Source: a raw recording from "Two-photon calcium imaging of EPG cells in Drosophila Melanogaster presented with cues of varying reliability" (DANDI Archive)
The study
The authors image EPG head-direction (compass) neurons in head-fixed Drosophila walking on an air-supported ball, with a bright stripe and/or wind as direction cues, to ask how cue reliability shapes the head-direction signal and how cues are combined and learned.

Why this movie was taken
It is one of many recordings across flies and cue blocks. Here an adult female (fly 38, 60D05/GCaMP7f) has only the stripe, in closed loop (it moves with her turns), after a block pairing stripe and wind. Two-photon view of the protocerebral bridge, which runs across the frame; each half maps the full circle of directions. GCaMP7f brightens with calcium. Top: fluorescence, mean of 12 planes, so depth is lost. Bottom: rise above each pixel's 20th percentile in this clip; steady signal is removed and leftover brain movement also shows. 183 frames, 0 to 59.47 s, about 0.33 s apart, each averaging 3 volumes; rigid motion correction, smoothing, fixed contrast; rotated 90 degrees, possibly mirrored; scale not recorded. Ball heading: turns about 6-17 s, nearly constant to 28.5 s, turns about 30-37 s, constant to 45 s, then smaller turns. The clip is the stretch with most turning among three random ones.

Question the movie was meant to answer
Where along the bridge is EPG activity, and does its position or strength change as the fly turns or stays still?

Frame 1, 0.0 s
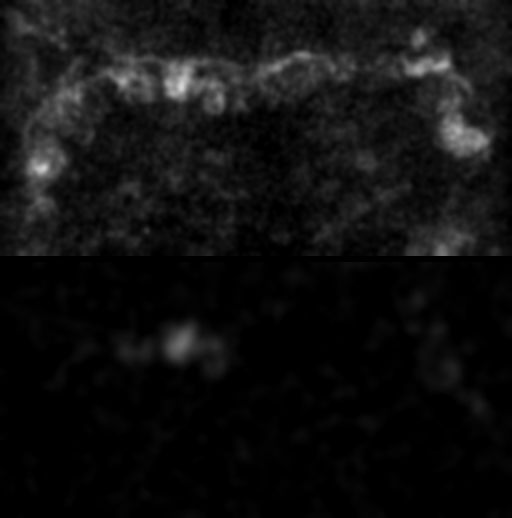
EPG neurons are the fly's compass cells. Each has dendrites in one wedge of the ring-shaped ellipsoid body and sends an axon to one glomerulus of the protocerebral bridge, the arched structure seen here. In other work, local excitation and broad inhibition confine activity to one bump on the ring. Turning signals, relayed by PEN neurons, push the bump around, while visual input through ring neurons ties it to landmarks. Because each bridge half receives a full copy of the ring, one heading should appear as two active zones that shift together. With wind now removed, this block tests how well the stripe alone guides the bump during turns and pauses.

Just before the first turning bout, calcium is raised most in one glomerulus in the inner-to-middle part of one half, with weaker rises in its neighbours, as expected of a bump with graded flanks. The other half shows only a faint rise along its outer arm. That place fits a matching copy, since the two maps repeat in the same order along the bridge, but it is too weak to be sure. The bright outer ends in raw fluorescence barely register as a rise, so they probably reflect dense GCaMP7f or steady activity.

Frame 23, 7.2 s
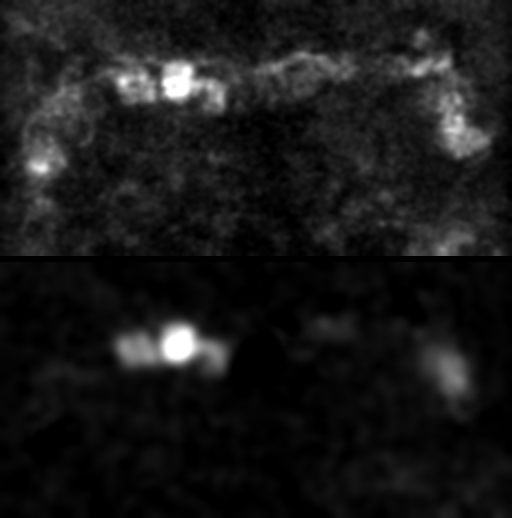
As the fly starts to turn, the EPG bump strengthens sharply without changing place. While heading was still steady, calcium in the leading glomerulus fell to less than half within about 1.5 s and stayed low through 5.9 s, yet the same site remained the most active in nearly every frame, so the compass probably kept its direction at low gain. That glomerulus then rises at least fivefold between 5.9 and 6.5 s, and both its neighbours rise strongly with it.

By 7.2 s the outer arm of the other half has risen too, which supports the matching copy suspected earlier. Paired rises, also clear in raw fluorescence, argue against brain movement as the cause.

In other work, EPG bump intensity in the bridge grows with turning speed [PMC5440168]. Here, turn-related PEN excitation, feeding back onto EPG neurons, probably raised the bump, though general arousal or the stripe's motion could contribute. The peak has not yet shifted: the turn may still be smaller than one glomerulus's span, or the bump may lag behind it.

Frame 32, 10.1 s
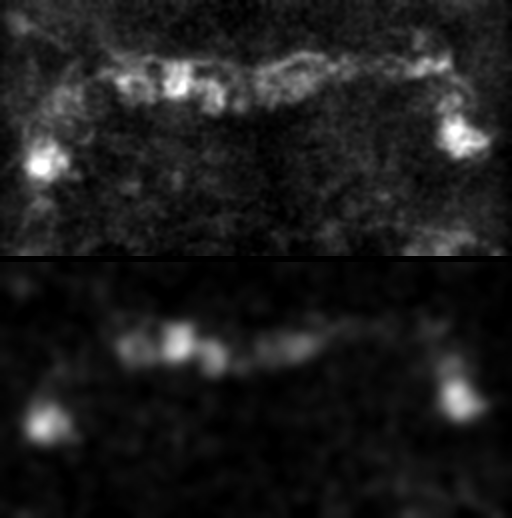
The EPG bump first rocks within about one glomerulus, then breaks from its site abruptly. Up to 9.8 s the same glomerulus leads while its flanks trade strength: near 8.2 s the inner flank gains and the other half's zone slides toward its outer tip, and by 9.8 s both have reversed. Such matched shifts fit two copies of one compass nudged back and forth.

By 10.1 s the leader has weakened, its inner neighbour has gained, and calcium has risen at both outer tips and in the other half's inner glomeruli. On a ring this is probably one bump moving fast: activity leaving a half's inner or outer end reappears at its opposite end. PEN drive probably pushes it, with the stripe correcting. Frame averaging and GCaMP7f decay could blend old and new positions, though a briefly split bump remains possible.

The outer tips, earlier taken as mostly steady signal, clearly carry changing EPG activity.

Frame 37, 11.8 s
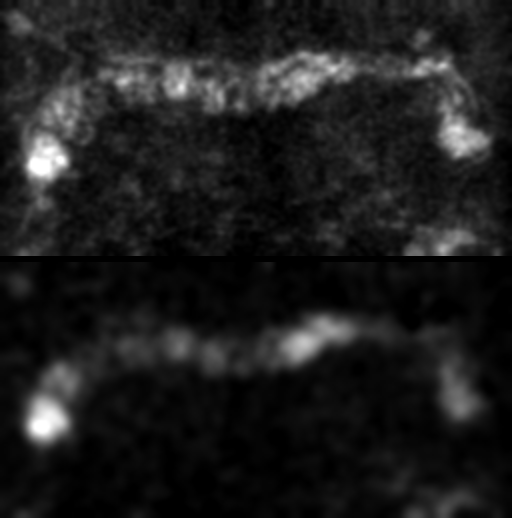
The EPG bump starts a graded handover across the seam of the map but does not finish it. In the half that led before, the old inner-to-middle leader fades unevenly to about half its 10.1 s strength, while the outer tip strengthens and then recruits its inward neighbour. In the other half, the outer tip peaks near 10.5 s and then loses more than half its rise, as the inner glomeruli and next their outward neighbours brighten.

Activity is therefore added inward in one half and outward in the other, the same way along the bridge, as expected of a single bump rotating through the seam. Old and new zones stay raised together for over a second, however, and the old leader recovers slightly near 11.1 s. GCaMP7f decay alone is an unlikely explanation, so the compass may be divided between two places.

The fly turned back by about 41° on the ball between the samples at 9.0 and 10.5 s, so PEN neurons of one side probably began the shift by exciting EPG neurons just ahead of the bump. Heading has changed little since, which may be why the handover is stalling before broad inhibition silences the old place.

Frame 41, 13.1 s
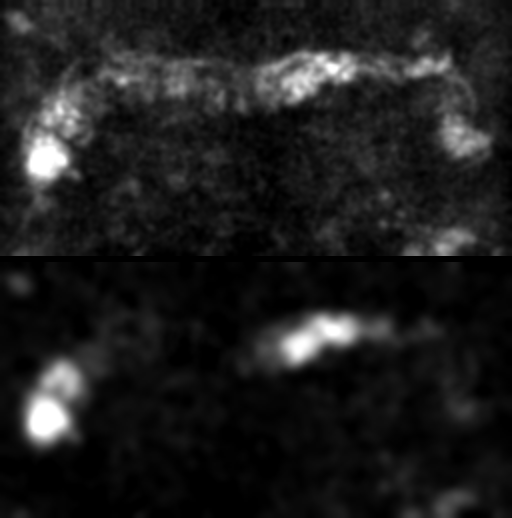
The EPG compass leaves a divided state and gathers at the newer of its two places as the fly turns. From 11.8 to 12.7 s the handover stalls. The newer zones, at one half's outer tip and the other's inner glomeruli, lead but weaken slightly at 12.1 s, while the old leader briefly recovers and its partner in the other half's outer arm stays raised.

By 13.1 s, within about one frame, both new zones strengthen sharply and both old ones fall nearly to baseline. These opposite changes at matched places are hard to explain by brain movement.

A separate second peak that recovers fits poorly with a mere trailing edge, which favours a bump split between two places. The ball heading swings by about 66° between the samples at 12.0 and 13.5 s, the same way as the turn near 10 s. Renewed PEN drive therefore probably raised the zone ahead until shared inhibition silenced its rival, as ring-attractor models predict; stripe input may have tipped the balance. The result is a single, narrower, stronger heading signal.

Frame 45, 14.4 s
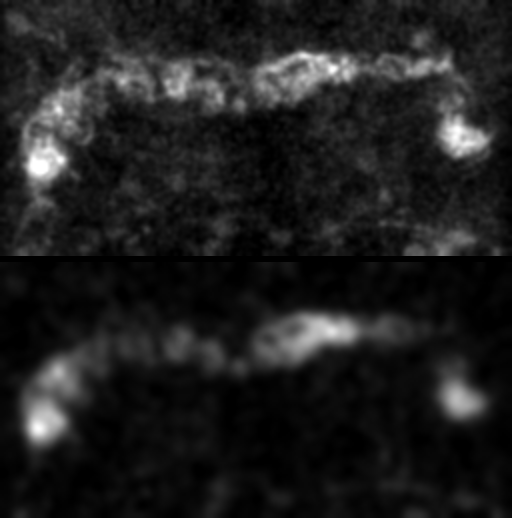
The EPG bump strengthens, reaches its farthest point past the seam, then broadens and begins to fall back. By 13.4 s calcium rises in the outer-tip zone's inward neighbour in one half and the matching outward neighbour in the other. At 13.7 s the next glomeruli ahead are raised too, though less. This advance in both copies fits continued turn-related PEN drive.

From 13.7 s both zones weaken as the outer tip of the second half brightens, joined by 14.4 s by weaker rises in the first half's inner glomeruli. These form a matching pair, next to the main zones across the map's seam. Over the same second the leading flank loses between a third and a half of its rise in both halves. The main zones still lead, so the compass is broad rather than moved.

The ball heading is near the extreme of this turn at 13.5 s and has turned back by about 11° at the next sample, 15.0 s. A turn reversal, with PEN drive changing side, probably starts the bump back across the seam, though stripe correction could help. Weaker peak excitation may also have relaxed inhibition, letting other EPG neurons rise.

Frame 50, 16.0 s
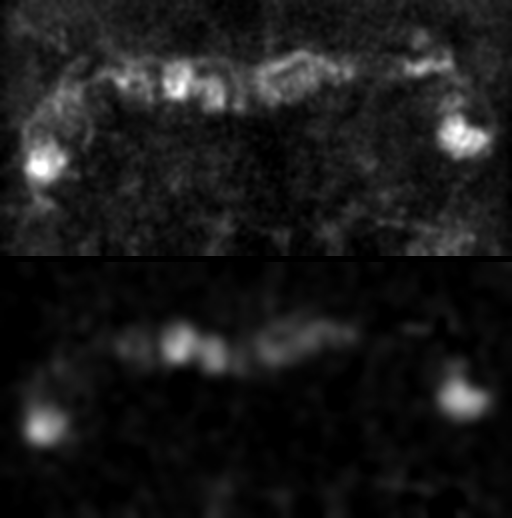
The EPG bump moves back across the map's seam toward its starting place, slowly at first and then by a quick handover. Until 15.4 s the first half's outer tip and the second half's inner glomeruli still lead, and the second outer tip dips briefly.

By 15.7 s both zones retreat seamward: the first half loses the outer tip's inward neighbour before the tip itself, and the second half's peak slides inward. By 16.0 s the first half's original leader and its inner neighbour are strong, matched by the second half's brighter outer tip, while the former zones are weaker but still raised.

These paired changes reverse the 10-12 s sequence. The ball heading also reverses, turning back by about 28° between the samples at 15.0 and 16.5 s, so PEN drive from the opposite side probably rotates the bump backward, with stripe correction possible. The intervening glomeruli stay dim, arguing against a full forward lap. The old leader began rising by 15.4 s, before its neighbour nearer the seam, so revival of a suppressed second peak may also contribute.

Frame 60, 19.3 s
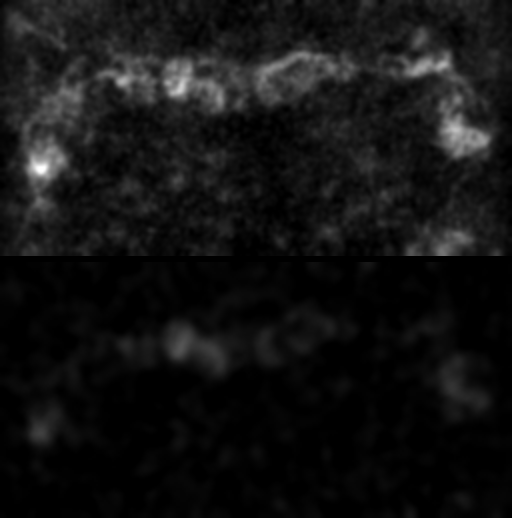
The EPG bump finishes its return across the seam, then loses strength in place as the turning bout ends. At 16.7 s the second half's outer tip peaks, matched by the first half's original leader and inner neighbour, while the first outer tip weakens. This supports the backward shift inferred at 16.0 s and leaves the bump within about one glomerulus of its starting place.

From 17.0 s, as heading becomes nearly constant, calcium declines in all these zones over two seconds or more, with the second outer tip dropping steeply after 18.6 s. The first half's leader and inner neighbour remain faintly raised at 19.3 s. The slow fall probably tracks declining firing, not GCaMP7f decay alone.

As before the bout, the compass seems to hold its direction at low gain, probably because turn-related PEN drive or arousal has fallen. The former zones stay weakly raised until about 18.6 s, so the fading profile is broad and its direction less certain.

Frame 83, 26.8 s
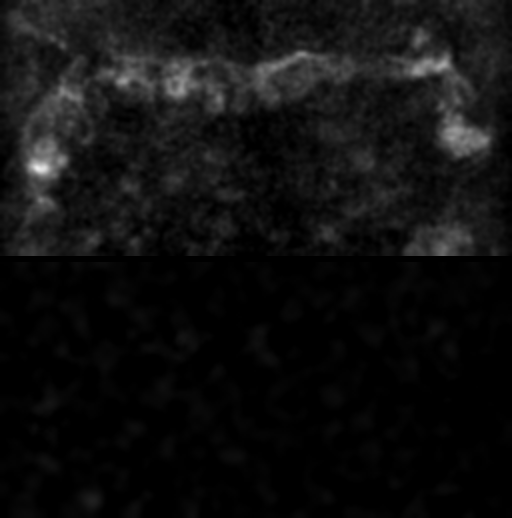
The EPG bump narrows, then sinks to its low baseline while the fly holds a nearly constant heading. The flanking glomeruli and outer tips fade first, leaving the original leader alone above baseline at 20.6 and 21.9 s. It rises modestly at 22.9 s with both outer tips, so the old direction was probably still held weakly until then. By 24.2 s the leader is lost and only the second half's outer tip stands out. A structure outside the bridge also brightens slightly then, so brain movement may contribute, and I would not call this a shift.

By 25.5 s and still at 26.8 s no zone stands out. EPG neurons need not be silent, since the 20th-percentile baseline hides steady activity. Low-gain holding, which I proposed at 19.3 s, therefore cannot be tested after about 24 s.

The fly is probably standing still, with PEN drive and arousal low. If the stripe stayed on, its ring-neuron input alone did not sustain a strong bump.

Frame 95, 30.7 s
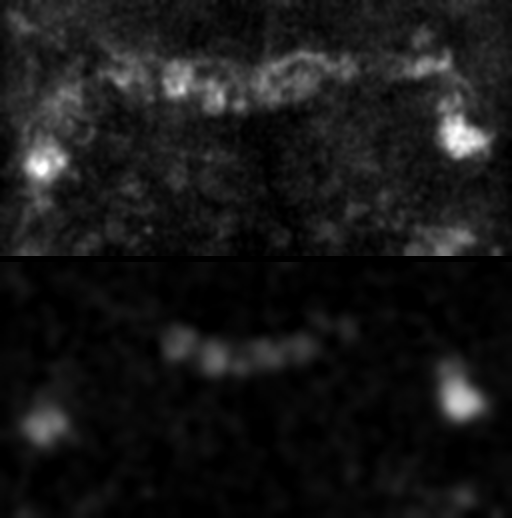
The EPG bump switches back on as turning resumes, close to where it was last seen, and spreads across the map's seam. No zone stands out through 28.8 s, with at most a hint at 29.4 s. By 30.1 s calcium is strongly raised in the second half's outer tip, matched by the first half's original leader and its inner neighbour. That return suggests the network kept its direction at low gain, as I proposed at 19.3 s, though stripe input could have set it anew.

By 30.7 s the original leader has slipped below its inner neighbour, while the first half's outer tip and the second half's inner glomeruli rise. The second outer tip is still strengthening, however, so the bump is broad across the seam rather than moved over. Ball heading has changed by only a few degrees, and in the opposite sense to the turn at the 10 s crossing, so sustained PEN drive toward the seam is unlikely. Weak early tuning of the reactivated network, with inhibition not yet strong enough to sharpen the bump, is probably a better explanation. Matched rises, large in raw fluorescence, make brain movement an unlikely cause.

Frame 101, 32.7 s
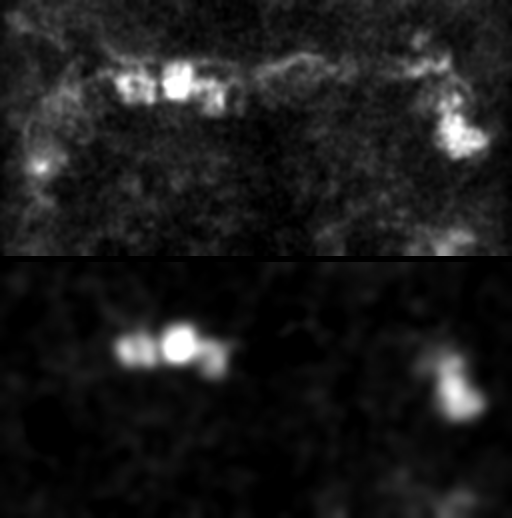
The EPG bump sharpens onto its original site and reaches high gain after a brief contest with the far side of the seam. By 31.4 s the first half's original leader has recovered clear dominance, while that half's outer tip and the second half's inner glomeruli fade. The rival zones return at 31.7 s, each reaching one glomerulus further from the seam, as the leader and the second outer tip dip. They linger at 32.0 s and are gone by 32.3 s.

This opposite-phase exchange resembles the conflict near 12-13 s, but now the old place wins. Shared inhibition probably silences the rival once turn-related drive lifts the stronger zone, though rapid back-and-forth turns could look similar.

By 32.7 s the leader's outward neighbour has strengthened, and the second half's activity spreads inward along its outer arm. These matched extensions point away from the seam. The ball heading has been creeping the opposite way to the 10 s turn, by roughly 14° since 30.0 s, so PEN drive of the opposite side is a likely cause.

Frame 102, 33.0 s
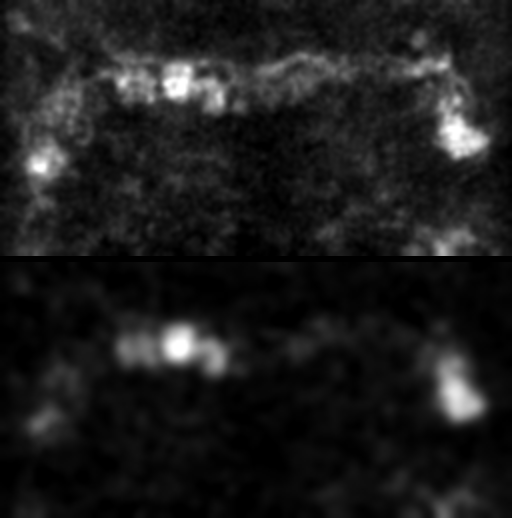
The EPG bump pulls back its outward flank within about one frame while staying anchored on its original site. The first half's outward neighbour loses roughly 40% of its rise, and the leader and inner neighbour fall only slightly. In the second half, the outer tip holds and activity along the outer arm retreats a little toward it. The spread away from the seam at 32.7 s was therefore brief, so the opposite PEN drive was not sustained; a small back-and-forth turn fits.

Faint rises also reappear in the first half's outer tip and inward neighbour and in the second half's inner glomeruli, the same matched places as the earlier rival. Shared inhibition may have eased slightly as the bump's total activity dropped, or PEN drive may be tilting it seamward again. The structure outside the bridge does not brighten with them, so movement is not an obvious cause, but these rises are weak and I would not call this a new crossing yet.

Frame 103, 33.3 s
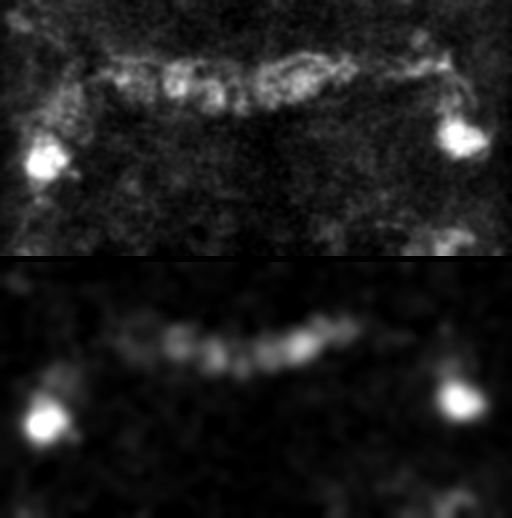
The EPG bump leaves its original site within about one frame and now straddles the map's seam. In the first half, the original leader loses well over half its rise and drops below its inner neighbour, while the outward neighbour nearly vanishes and the outer tip surges. In the second half, activity along the outer arm collapses while the outer tip stays strong, and the inner glomeruli brighten. These matched losses and gains are clear in raw fluorescence, so brain movement is unlikely.

The faint rises at 33.0 s were therefore probably the start of this shift. Unlike at 31.7 s, the second outer tip holds instead of dipping as the new zones rise, which fits one bump rotating through the seam better than a rival switching on. PEN drive is probably pushing it in the same direction as at 10 s, perhaps in a fast turn.

The bump is broad, and frame averaging and GCaMP7f decay may blend old and new positions, so the crossing is not yet complete.

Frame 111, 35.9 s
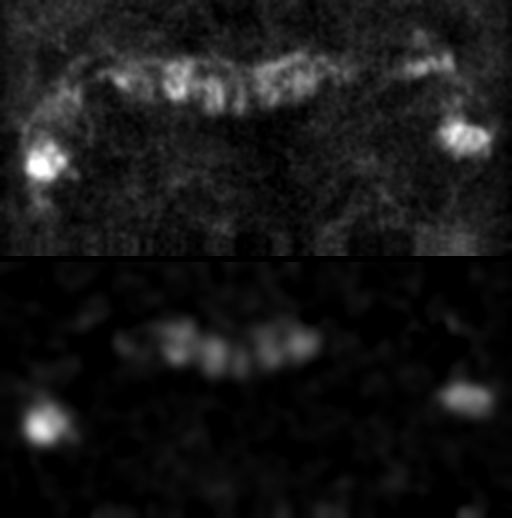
The EPG bump does not complete the crossing suggested at 33.3 s; it stalls across the map's seam, broadens, then loses strength. Through 35.0 s both outer tips and the inner glomeruli of both halves stay raised together. By 34.3-34.6 s activity also extends outward in both halves and, faintly, along both outer arms. These are the matching flanks on either side of the seam, so the bump widens rather than rotating clearly one way.

The fly meanwhile keeps turning: its ball heading moves about 69° between 33.0 and 36.0 s, in the direction of the 10 s crossing. Balanced back-and-forth turning is therefore not the obvious cause. The bump shifts onto the seam at the start and then lags behind the turn, perhaps because stripe input or competition from the old site opposes PEN drive.

From 35.0 s calcium declines, steeply by 35.6 s. At 35.9 s only the inner glomeruli and the two tips remain, one tip much weaker than the other. Smeared registration edges and distorted bridge shape at 35.6-35.9 s indicate brain movement, so neither the narrowing, the tip imbalance nor the full size of the drop can be read as a change in the compass.

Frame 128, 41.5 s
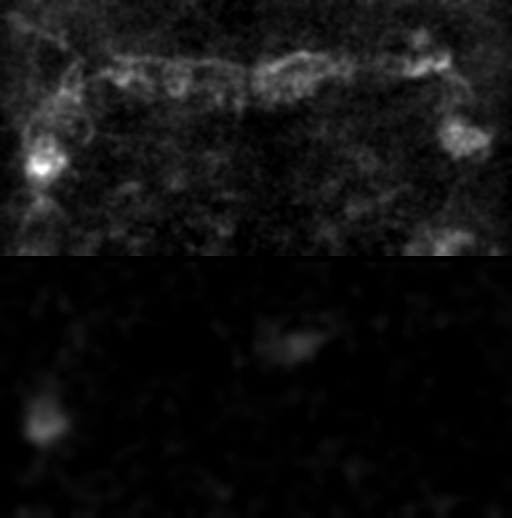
The EPG bump slides off the map's seam to its far side, then fades as the fly stops turning. By 36.9 s bridge shape is restored and the two outer tips are nearer in strength, so the imbalance at 35.9 s was indeed partly brain movement. The first half's inner glomeruli fade outermost first, and most are lost by 37.9 s, but their partner, the second outer tip, lingers until about 40.5 s. The other matching pair, the first outer tip and the second half's innermost glomeruli, dips at 37.9 s, recovers at 38.6 s and is all that remains at 41.5 s.

The crossing that stalled at 33-35 s is thus finally completed. Ball heading turns the same way by about 13° more between 36.0 and 37.5 s and then stays constant, so PEN drive probably started this step. The remaining slow loss of the old side during stillness probably reflects residual competition, or a stripe input pulling the bump to its place.

The decline over more than three seconds, too slow for GCaMP7f decay alone, probably reflects falling turn-related PEN drive or arousal. The stripe alone, if visible, does not sustain a strong bump.

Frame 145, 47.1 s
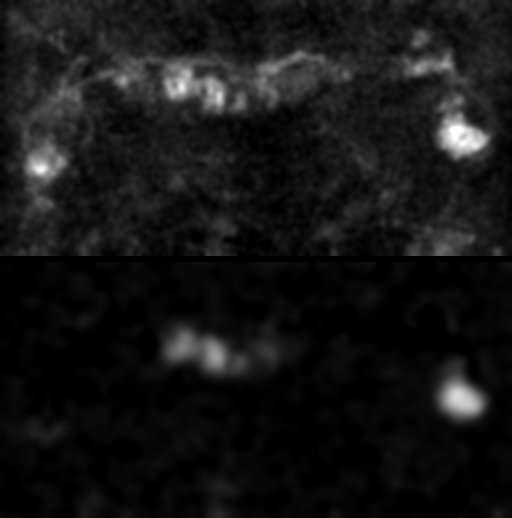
The EPG compass regains strength as the fly resumes turning, first where it faded and then on the other side of the map's seam. While heading stayed constant, the surviving pair, the first half's outer tip and the second half's inner glomeruli, sank slowly and was nearly gone by 46.1 s. A faint rise in the second outer tip near 43.5-44.8 s coincided with brightening outside the bridge and did not last, so I would not call it an early shift.

At 46.4 s the same pair brightens again, so position was probably held at low gain through the pause, as it seemed to be before 30 s. By 46.7 s both outer tips and both halves' inner glomeruli share the activity. By 47.1 s calcium is strong in the second half's outer tip and in the first half's original leader and its inner neighbour, while the first outer tip is near baseline. The bump is thus back on its original side.

Ball heading has turned only about 6° by 46.5 s, in the same sense as at the 16 s return. PEN drive therefore fits the direction, but the bump moves by at least one glomerulus, more than that turn predicts. Stripe correction, or faster turns between heading samples, could account for the rest.

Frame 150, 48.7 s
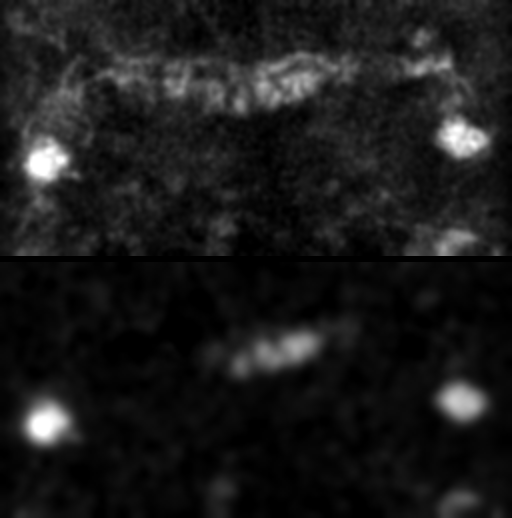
The EPG bump holds its original-side position for about a second, then swings back onto the map's seam in roughly two frames. Through 48.0 s the second half's outer tip stays strong, with the first half's original leader and its inner neighbour, the leader gaining slightly. At 48.4 s those two glomeruli fade into a low, broad profile across the midline while the first outer tip begins to rise. By 48.7 s this tip is very strong and the second half's inner glomeruli are raised. The original leader is nearly gone, and the second outer tip's inward neighbour has lost over half its rise.

These matched changes resemble the shift at 33.3 s. Ball heading turns about 25° between the samples at 48.0 and 49.5 s, in the same direction as at the 10 s crossing, so PEN drive of that side probably moves the bump. Structure outside the bridge also brightens, but movement alone would not explain paired gains and losses.

The second outer tip remains strong, so the bump straddles the seam rather than having crossed it. The return to the original side at 47.1 s was therefore no lasting reset.

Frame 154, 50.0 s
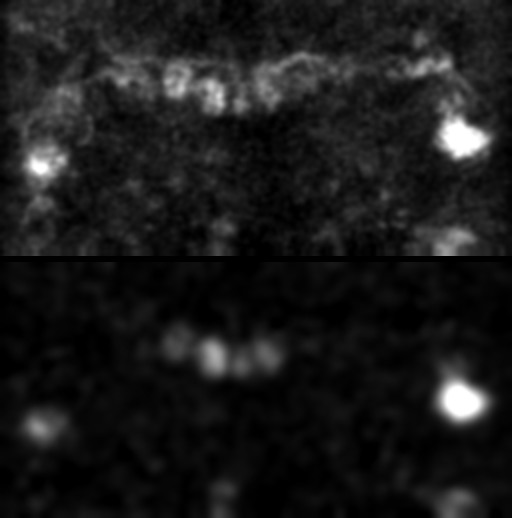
The EPG bump rotates back off the map's seam to its original side, reversing its swing of a second earlier. It straddles the seam almost unchanged through 49.0 s. From 49.3 s the outer of the second half's raised inner glomeruli fades and is nearly lost by 49.7 s, while the innermost one and the first outer tip weaken but stay raised. In step, the first half's inner glomeruli brighten, with the original leader joining at 50.0 s. The second outer tip strengthens to become the brightest site, and its inward neighbour begins to rise.

Activity thus leaves the trailing side first and recruits glomeruli in order on the leading side, in both copies. This fits one bump rotating in the direction of the 16 s return better than a distant rival switching on. Ball heading also turns back, by about 24° between the samples at 49.5 and 51.0 s, so PEN drive has probably reversed, though stripe correction could contribute.

The old zones are still raised, so the handover is incomplete; GCaMP7f decay may account for part of that remnant.

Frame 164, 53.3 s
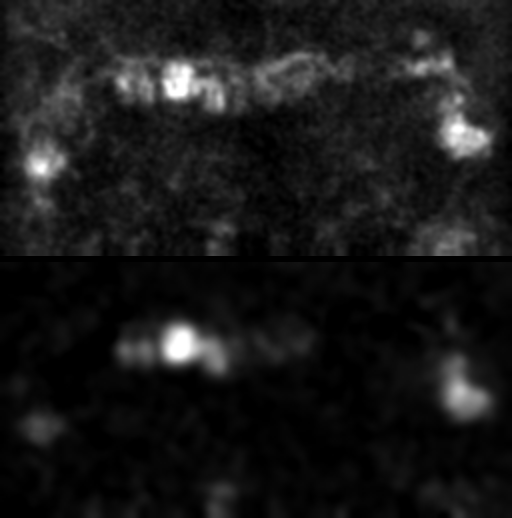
The EPG bump settles back on its original side and then moves about one glomerulus further from the map's seam, slowly and in order. By 51.0 s the trailing pair, the first half's outer tip and the second half's inner glomeruli, is mostly gone, so the 50.0 s remnant was probably fading activity.

In the first half, the lead passes gradually from the inner neighbour to the original leader by 52.0-52.3 s. In step, the second outer tip recruits its inward neighbour. Ball heading keeps turning the same way, by about 29° between the samples at 51.0 and 54.0 s, which fits modest, sustained PEN drive in one direction, without a rival switching on.

The trailing pair returns weakly at 52.6-52.9 s and is fainter and more diffuse by 53.3 s, probably from a small turn back or briefly eased inhibition. By 53.3 s the original leader is by far the strongest in its half and new rises lie outward of it. The second outer tip drops sharply, as expected if activity is leaving it, but its inward neighbour stays modest, so the copies match in place more than in strength.

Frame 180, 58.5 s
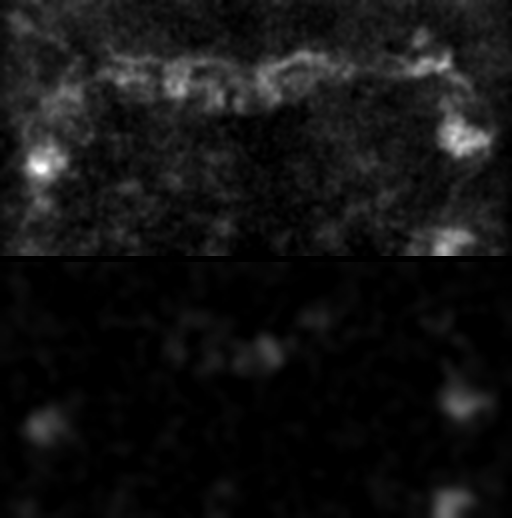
The EPG bump stops advancing, slides back about one glomerulus toward the map's seam, then fades while straddling it. Through 54.9 s the first half's original leader and its inner neighbour hold, matched by the second outer tip and its inward neighbour. The outward rises seen at 53.3 s only flicker, so they did not begin a further step.

By 55.9 s the leader has fallen sharply, and activity spreads across the first half's inner glomeruli to the second half's innermost one. In step, the second outer tip brightens as its inward neighbour fades slightly. Ball heading turns about 17° between 54.0 and 55.5 s, back in the direction of the 10 s crossing, so these matched changes fit a small turn driving PEN neurons of the opposite side, with stripe correction possible.

Calcium then declines over about 2.5 s as heading levels off, probably with falling turn-related drive or arousal. By 58.5 s only the second half's innermost glomerulus and both outer tips stand out faintly. The balance may have drifted a little further toward the far side, but the signal is weak and brightening outside the bridge suggests movement, so this last shift is uncertain.

